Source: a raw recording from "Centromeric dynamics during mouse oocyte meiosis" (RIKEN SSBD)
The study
Confocal time-lapses of mouse oocytes in meiosis, on SUMO, PIAS ligases, Sgo2 and PP2A at centromeres, and on centromeric cohesion.

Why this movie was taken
It is one of several recordings of a fusion placed at kinetochores, mEGFP-Rec8 fragment-mCherry-CENP-C. By its name the fragment here is non-cleavable ("mut" in the file name); sister recordings use a cleavable one, so this is presumably the control for a cleavage reporter. Left: fluorescence, green mEGFP and magenta mCherry, probably both on the fusion (the archive's colour key seems copied from another set); overlap looks white. It is a maximum projection of 5 planes 3.9 µm apart, so depth is lost and spots may overlap or fall between planes. Right: transmitted light, middle plane only. Field 35 µm, 0.138 µm per pixel; 192 frames about 2 min apart, 0 to 381.3 min, 2 of them missing and black. The meiotic stage at the start is not recorded. Whole-field jumps are probably microscope re-centring. Images are smoothed, with fixed contrast per channel; bleaching is uncorrected, so the channels may fade differently.

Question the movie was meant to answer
How do the green and magenta signals at kinetochores compare over time, and how are the spots arranged as meiosis proceeds?

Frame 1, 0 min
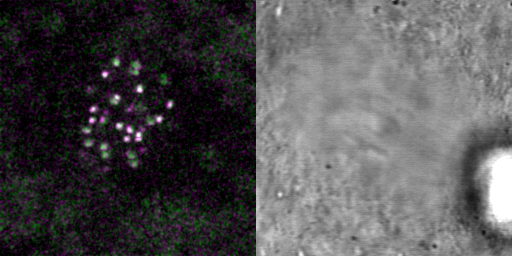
The system is the meiotic chromosomes of a mouse oocyte, seen through their kinetochores. In meiosis I, 20 homologous pairs (bivalents) carry 40 functional kinetochores, because sister kinetochores act as one. Rec8 cohesin holds the bivalents together. From other work, separase cleaves arm Rec8 at anaphase I to release homologues, while Sgo2 and PP2A keep centromeric Rec8 resistant by dephosphorylating it, so sisters stay joined until meiosis II.

The fusion puts a Rec8 fragment between mEGFP and CENP-C-anchored mCherry. Cutting a cleavable fragment would free mEGFP and leave mCherry behind; this mutant should keep both, so it tests whether any mEGFP loss comes from something other than cleavage.

Now both fluorophores sit together on roughly 25 to 30 resolvable kinetochores, as expected for an intact fusion; overlap and gaps between planes could hide the rest. Their ratio varies from spot to spot, perhaps with depth. The kinetochores scatter through a volume about 12 by 15 µm, with no clear plate or two separated sets. They lie in a smooth zone that excludes cytoplasmic granules, with no evident nuclear envelope or nucleolus, so the oocyte has probably passed nuclear breakdown and is in prometaphase I with a forming spindle. The bright body nearby is probably an injection oil droplet.

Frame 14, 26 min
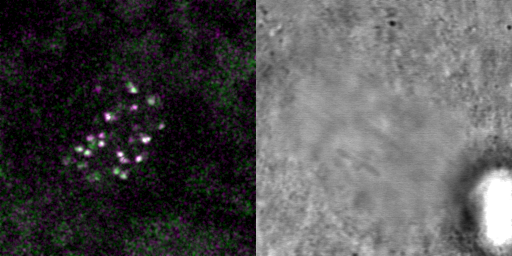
The bivalents are still in prometaphase: their kinetochores keep being repositioned without settling into a plate or separating into two sets. The arrangement differs so much every few minutes that single kinetochores cannot be followed, although some of this may be spots shifting in depth or the spindle turning. Microtubules and motors are probably pushing and pulling the bivalents. In mouse oocytes, other work shows that many attachments form and are corrected over hours before stable biorientation.

By 26 min the kinetochores occupy a slightly narrower, slanted band, about 15 by 9 µm. Faint streaks in the granule-free zone run roughly across it; if they are spindle fibres, the bivalents may be starting to gather across the spindle axis. The group was broader at 22 min, so this is tentative.

mEGFP and mCherry still coincide on most spots, with no consistent loss of mEGFP. That fits an intact fusion, but before anaphase separase should be inhibited anyway, so resistance to cleavage is not yet tested.

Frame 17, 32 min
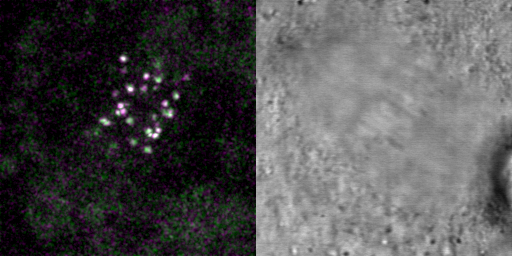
The bivalents may be starting to orient toward opposite spindle poles, although they have not formed a tight plate. From 28 min, many kinetochores lie along the two long flanks of the slanted band, and at 32 min groups on opposite flanks are about 5 to 6 µm apart with fewer between them. The streaks persist through the interval, still running across the band. They may be spindle fibres or the stretched bivalents themselves, and either would support a spindle axis in that direction. If so, the flanks could hold homologous kinetochores pulled to opposite poles while cohesin keeps the homologues joined. The projection cannot confirm which kinetochores are partners.

Alignment is incomplete: some kinetochores remain in the middle and one lies apart near one end. This is not anaphase, as the flanks do not move steadily apart. The group's shift largely follows the surrounding cytoplasm and droplet, so it does not show spindle migration.

mEGFP still coincides with mCherry on most kinetochores, so no selective loss is evident.

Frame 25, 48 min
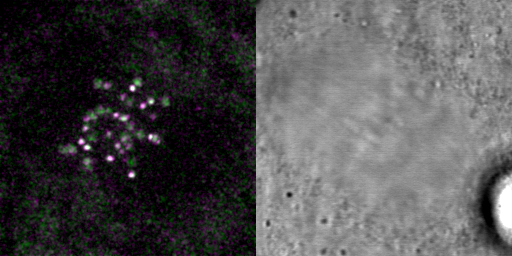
The bivalents remain in prometaphase I, and the two-flank arrangement suggested at 32 min has not held. Kinetochores line up along opposite long sides of the slanted band at 34 and 40 min, but scatter at 38 and 42 min. By 48 min they occupy a broader region, about 14 by 12 µm, with an arc of kinetochores along one side, many inside and several outlying. Stable biorientation is therefore less likely than the earlier note implied; bivalents are probably still gaining, losing and correcting attachments, though spindle tilt could also make the flanks come and go in projection.

The streaks keep their direction across the band, so a spindle axis may already be set while the chromosomes on it are still unsettled.

About 35 kinetochores can be resolved, nearer the expected 40. mEGFP and mCherry persist together on most; the spots that look richer in mEGFP are mostly the blurred ones, suggesting a focus effect rather than cleavage.

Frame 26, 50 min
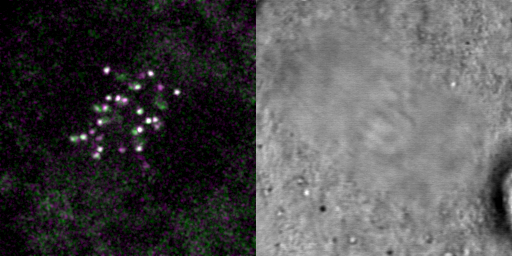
The bivalents are still in unaligned prometaphase I, with kinetochores spread over about 14 by 13 µm and neither a plate nor two separating sets. Kinetochores now leave a sparse patch a few micrometres wide in the middle of the group. In other work, mouse bivalents often pass through a ring-like prometaphase belt around the rim of the future spindle equator (PMC12457643), but one frame cannot show that here. The oocyte or focal plane also shifted, since the granules and droplet changed together, so the new arrangement cannot be put down to chromosome movement alone.

Curved contours show in and beside the sparse patch and look like chromosome arms, so at least some of the streaks are probably chromosomes and not spindle fibres. The dominant direction of the streaks is still the same as at 26 to 48 min, however, so a shared spindle axis remains the likelier reading.

About 30 kinetochores are resolved, and most of the sharp ones carry both mEGFP and mCherry. Fewer look blurred and mEGFP-rich than at 48 min, which supports a focus effect; there is still no sign of mEGFP loss.

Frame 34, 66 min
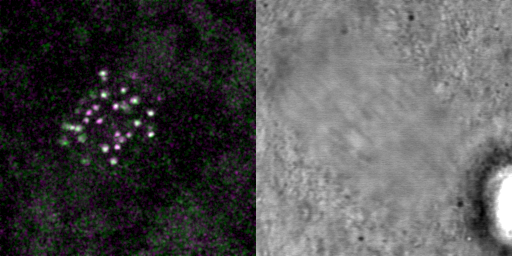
The bivalents remain in prometaphase I, but they probably keep a shared spindle axis despite their changing positions. Opposing pull shows briefly at 52 min, when nearly all resolved kinetochores line two flanks about 5.4 µm apart with an almost empty gap, by far the clearest such arrangement yet. Looser flanks follow at 56 and 58 min. By 60 to 64 min more kinetochores lie between them, and at 66 min they spread over about 13 by 12 µm around a small sparse centre. Homologous kinetochores may therefore be pulled toward opposite poles while cohesin holds the pairs together, but attachments are still being corrected, or the group is lying differently in depth. The flanks do not move progressively apart, so this is not anaphase.

Straight streaks across the band are clear at 60 and 64 min and keep their earlier direction; fibres or stretched bivalents could produce them.

The group's late shift accompanies the droplet and a focus change, so it is not evidence of spindle migration. mEGFP persists on most kinetochores; some inner ones look mCherry-richer at 66 min, but the ratio varies between frames, so selective loss is not shown.

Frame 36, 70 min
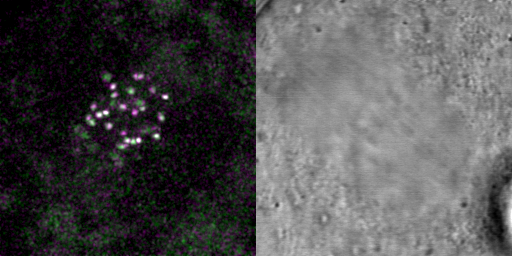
The bivalents remain in prometaphase I, probably still being moved about on a spindle whose axis keeps its direction. From 66 to 68 min much of the kinetochore pattern survives as the group shifts with the cytoplasm, so some neighbours can be matched over 2 min. By 70 min the pattern has rearranged, but the granules and droplet show another focus change, so turning or a depth shift may account for much of it.

About 30 kinetochores now cover roughly 12 by 11 µm. A short row and a few scattered ones edge one side, others loosely line the opposite side 6 to 7 µm away, and several lie between. Some homologues may therefore be under opposing pull, but alignment is incomplete. Streaks still cross the band along the long direction of the granule-free zone, which modestly supports a spindle axis.

Most sharp kinetochores carry both mEGFP and mCherry, so the mCherry-richer look of some at 66 min has not progressed into general mEGFP loss.

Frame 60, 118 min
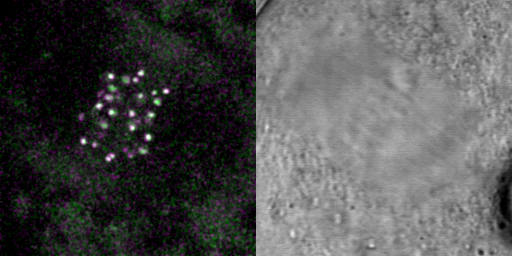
The bivalents remain in prometaphase I, but more of them probably come under opposing pull along a shared spindle axis, without locking into a stable plate. At 94 and 102 min most sharp kinetochores form two flanks about 5 to 6 µm apart with few between, a return of the arrangement seen briefly at 52 min. By 110 min the flanks are ragged, and at 118 min about 28 resolvable kinetochores spread over roughly 12 by 12 µm, several of them between the sides. Attachments are probably still being corrected, though spindle tilt could also fill the gap in projection. The flanks never move progressively apart, so cohesin is presumably still holding homologues together.

The parallel streaks, sharp at 94 and 110 min, lie among the kinetochores and run from flank toward flank. That placement favours stretched bivalents over spindle fibres alone, but does not identify partners.

mEGFP remains with mCherry on most kinetochores at 118 min, with no sustained selective loss. Resistance to separase is still untested before anaphase.

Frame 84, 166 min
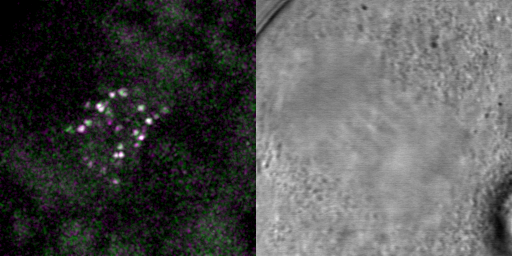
The bivalents are still in prometaphase I, repeatedly adopting an opposed arrangement without locking into it. At 142 min most kinetochores line two flanks about 6 µm apart with a nearly empty gap. By 150 and 158 min several lie between the flanks again, and at 166 min the two rows return at a similar spacing, with dim kinetochores between them and at one end. Because the spacing does not grow, cohesin is presumably still holding homologues together under opposing pull. The middle kinetochores may belong to bivalents correcting their attachments, or the spindle may be rocking in depth.

The streaks, sharpest at 126 and 142 min, keep running from flank to flank, supporting a lasting spindle axis. One end of that axis points toward the oocyte edge, but the edge and droplet also shift, so cortical migration is not shown.

About 24 kinetochores are resolved at 166 min. Most sharp ones carry both mEGFP and mCherry; the varying ratios show no sustained mEGFP loss.

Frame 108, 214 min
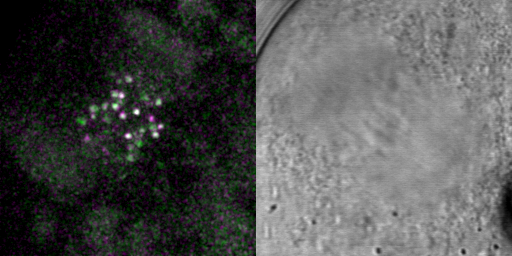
Most bivalents are now probably bioriented, or close to it, in late prometaphase I. Kinetochores line two opposing rows at 182, 190 and 206 min, more consistently than before and still only about 5 to 6 µm apart, so cohesin is presumably resisting the pull. The cortex-side row broadens at 198 min, the rows are sharp again by 206 min with an almost empty gap, and the gap partly fills at 214 min. The clarity of the rows changes from one 2 min frame to the next without lingering, while their spacing and the axis stay the same. Small, quick changes in tilt or in the depths sampled fit this better than many bivalents detaching and reattaching, so earlier notes probably gave attachment correction too much weight.

The bivalents lie near the middle of an elongated granule-free zone, as expected for a spindle midzone, and thick parallel streaks there at 214 min look like stretched bivalents. The oocyte edge is about 1 µm nearer along the likely spindle axis than at 166 min, about 19 µm from the kinetochores, but a focus change could produce that, so cortical migration remains unproven.

mEGFP persists with mCherry on most sharp kinetochores; at 214 min many are fainter in both, suggesting depth rather than cleavage.

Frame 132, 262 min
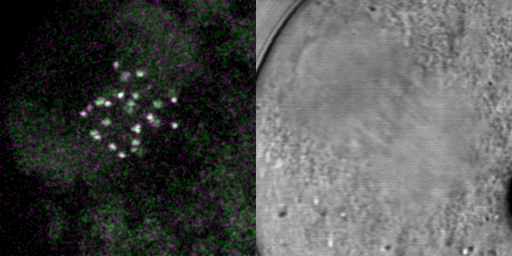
The oocyte remains in late prometaphase I, with most bivalents probably under balanced pull and anaphase not yet begun. Kinetochores form two rows at 222 min, loosen by 230 min and regroup at 246 min, still only about 5 to 6 µm apart, so the homologues are presumably still joined. At 262 min about 28 resolvable kinetochores spread over roughly 13 by 12 µm, with several between the rows and a few beyond them. A different tilt or depth could explain the filled gap, but the kinetochores lying outside a row toward one pole, as one also did at 222 min, suggest that a few bivalents are still misaligned.

Some kinetochores form close doublets about 1 µm apart; these could be sisters resolved separately or simply neighbours in projection. Streaks still run from row to row.

mEGFP and mCherry coincide on most sharp kinetochores. Over more than four hours mCherry has faded somewhat more than mEGFP, which is the opposite of what cleavage would give, so the fusion appears stable, a useful baseline before separase acts.

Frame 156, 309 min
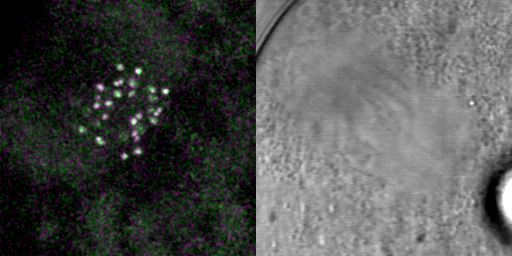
The oocyte still holds its homologues together in late prometaphase I, or possibly early metaphase I, with no anaphase. The kinetochores regroup into two rows by 270 min and largely keep them, with a few in the gap from 277 to 293 min and only a couple at 301 min. At 309 min about 28 resolvable kinetochores cover roughly 12 by 12 µm in two broad rows, with only one or two near the midline. The rows remain about 5 to 6 µm apart, as expected if cohesin is resisting balanced pull on most bivalents.

One kinetochore still lies about 2 to 3 µm poleward of the cortex-side row at 274 min, but the group is more compact by 309 min, so those bivalents may have aligned, or only looked displaced because of tilt. Parallel streaks still run from row to row. The oocyte edge lies about 18.5 µm from the kinetochores, slightly nearer than at 214 min and unchanged since 262 min, so a slow approach to the cortex remains possible but unproven.

A few kinetochores look mEGFP-rich at 301 min, but most sharp ones carry both fluorophores at 309 min, so there is still no selective mEGFP loss.

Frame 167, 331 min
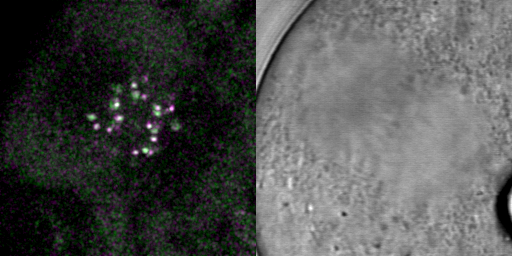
The oocyte still holds its homologues together in late prometaphase I or early metaphase I, and anaphase has not begun. Two rows remain recognisable at 313 min with a few kinetochores between them, stand out with an empty gap at 315 min, and are partly filled in at 317 min. By 319 min the droplet-side row is tight again, and at 327 and 331 min two looser flanks persist, still about 5 to 6 µm apart. Cohesin is therefore presumably still resisting opposing pull. Changes this large within 2 min and back again fit shifts in tilt or sampled depth better than bivalents losing their attachments.

Only about 22 kinetochores are resolvable at 331 min, compared with about 28 at 309 min. Those missing are probably out of the sampled planes or overlapping, since the streaks from row to row also become less distinct. The kinetochores shift with the oocyte edge and droplet, giving no sign of cortical migration.

One kinetochore on the outer flank looks mCherry-rich while a blurred neighbour looks mEGFP-rich. Most sharp ones carry both, so there is no general mEGFP loss, and separase resistance remains untested.

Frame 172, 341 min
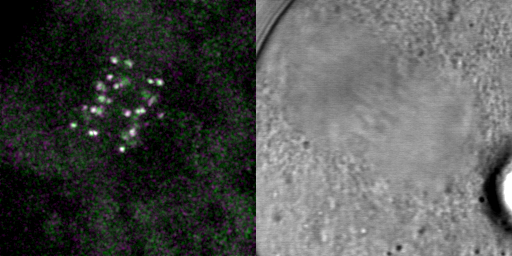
The oocyte still holds its homologues together, in late prometaphase I or metaphase I, and anaphase has not started. The kinetochores spread over about 12 by 12 µm at 333 and 335 min, with several between the rows, then draw apart into two rows with a nearly empty gap by 339 min. At 341 min the rows are broader but the gap stays mostly open, and the spacing, about 6 to 6.5 µm at 339 min, is again close to 6 µm. This quick return to nearly the same spacing fits bivalents under balanced pull, with cohesin presumably resisting separation while small changes in tilt or depth blur the rows.

About 25 kinetochores are resolvable, and the row-to-row streaks are distinct again, supporting depth or overlap rather than real loss at 331 min. The group moves with the droplet and oocyte edge, so spindle migration is not shown.

The droplet-side row looks mCherry-rich as a whole at 337 min, but the difference between the rows has almost gone by 339 min, and most sharp kinetochores carry both fluorophores at 341 min, so no lasting mEGFP loss has occurred.

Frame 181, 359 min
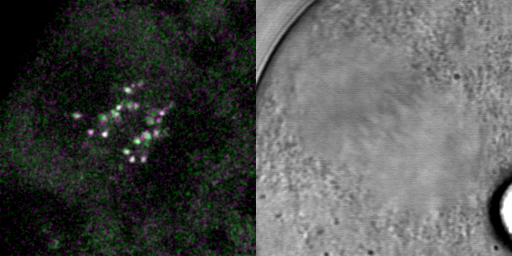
The oocyte is probably closer to metaphase I, as its bivalents hold their opposed arrangement more consistently, although homologues have not separated. From 343 to 359 min the kinetochores keep two rows with a mostly open gap, where earlier the rows often blurred within a few minutes. The rows lie about 5.7 to 6.3 µm apart, a few tenths of a micrometre wider than the usual 5.4 µm of the preceding hours. In other work, spindle elongation stretches homologous pairs in the passage from prometaphase to metaphase (PMC12457643), so the bivalents may be under slightly more pull that cohesin still balances. A spindle lying flatter in depth could also make the rows look steadier and farther apart.

At 359 min one kinetochore lies about 3 µm poleward of the cortex-side row, and a dim one lay similarly at 355 min. If they are the same, one bivalent may still be misaligned. The rows, oocyte edge and droplet shift together, so there is no sign of cortical migration.

About 23 kinetochores are resolvable. Some look mCherry-rich and others mEGFP-rich, varying between frames, with no loss of mEGFP relative to mCherry, so the fusion appears intact before separase acts.

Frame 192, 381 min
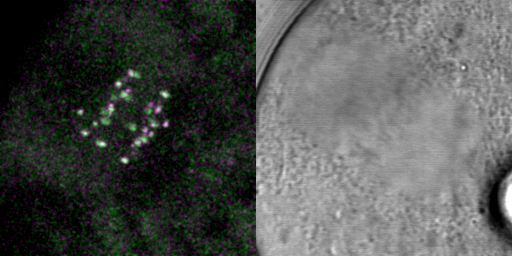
The recording ends with the oocyte in late prometaphase I or, more probably, metaphase I, its homologues apparently held together. Kinetochores keep two clear rows from 363 to 371 min and again to 381 min, with only a few between. At 373 min the kinetochores are smeared and doubled and the oocyte edge is jagged, so movement during the scan blurs that frame, but the rows remain. The steadiness seen by 359 min therefore lasts to the end. The rows lie about 5.6 to 6 µm apart without separating further, as expected if cohesin resists balanced pull.

One kinetochore stays about 2 to 3 µm poleward of the cortex-side row, near the same place along it, in most frames to 381 min. Its persistence makes one misaligned bivalent more likely. The oocyte edge is about 18 µm from the kinetochores, so the spindle, though probably pointing toward the cortex, has not reached it.

About 27 kinetochores are resolvable, and most sharp ones carry both mEGFP and mCherry. Over six hours mEGFP falls no faster than mCherry, so the fusion shows no general mEGFP loss. This is a useful pre-anaphase baseline, but no anaphase is seen, so the mutant's resistance to separase is never tested here.

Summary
In this mouse oocyte, microtubules presumably pull homologous kinetochores toward opposite spindle poles while Rec8 cohesin holds each bivalent together. At 0 min the kinetochores are scattered with no evident nuclear envelope, so the oocyte is probably already in prometaphase I. From 28 min two kinetochore rows appear briefly and blur again. They are clear at 52, 94, 102 and 142 min, recur more consistently from 182 min, and persist in nearly every frame after about 335 min. Streaks between the rows are probably stretched bivalents; they keep nearly the same direction throughout, and an elongated granule-free zone marks the likely spindle. The rows lie about 5.4 µm apart for most of the movie and about 5.8 µm in the last 45 min, as expected if cohesin balances opposing pull. Until then they often blur, for example at 262 and 317 min, and recover within one or two frames, which fits small changes in tilt or sampled depth better than mass detachment. At 381 min the oocyte is in late prometaphase I or metaphase I, perhaps with one misaligned bivalent. No anaphase occurs.

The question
The movie answers this partly. mEGFP and mCherry coincide on most sharp kinetochores from 0 to 381 min. Both fade, mCherry more, so the displayed mEGFP-to-mCherry ratio rises by about a tenth; cleavage would lower it, so unequal bleaching is the likely cause, though many bright kinetochores are saturated. By the same measure, the ratio falls to about half in a sister oocyte with the cleavable fragment around the time its kinetochores compact, and stays flat through a similar compaction in another non-cleavable one. The arrangement goes from scattered (0 and 50 min) to repeated and finally lasting opposed rows (142, 166, 301, and 339 to 381 min), never a single tight plate or separating sets. About 22 to 35 of the expected 40 kinetochores are resolved, and partners cannot be identified. Because anaphase is never seen, this movie alone cannot show whether the fragment resists separase.

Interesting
1. The rows become steadier and a few tenths of a micrometre wider after about 335 min. This could reflect bivalents stretching further as metaphase approaches, or a spindle lying flatter in depth. I am moderately confident that the change is real, less so of its cause. Finer z-sampling with labelled tubulin and kinetochore tracking would separate the two.

2. The cortex may come nearer. The oocyte edge lies about 21 to 22 µm from the kinetochore group along the likely spindle axis at 72 to 118 min, 20 µm at 166 min, 18.5 µm at 309 min and 18 µm at 381 min. This could be slow migration; in other work the mouse spindle relocates to the cortex before anaphase I (PMC6168559). My confidence is low: the droplet's distance also changes (about 19 µm near 200 min, 17 µm at the end), so a depth change or whole-cytoplasm movement could explain it. Whole-oocyte 3D imaging, with and without actin inhibition, would test it.

3. The droplet-side row looks richer in mCherry than the other row at 337 min, but not in the following frames, and the two rows match on average throughout. The likeliest cause is depth or channel offset. Bead-corrected 3D ratios would decide.

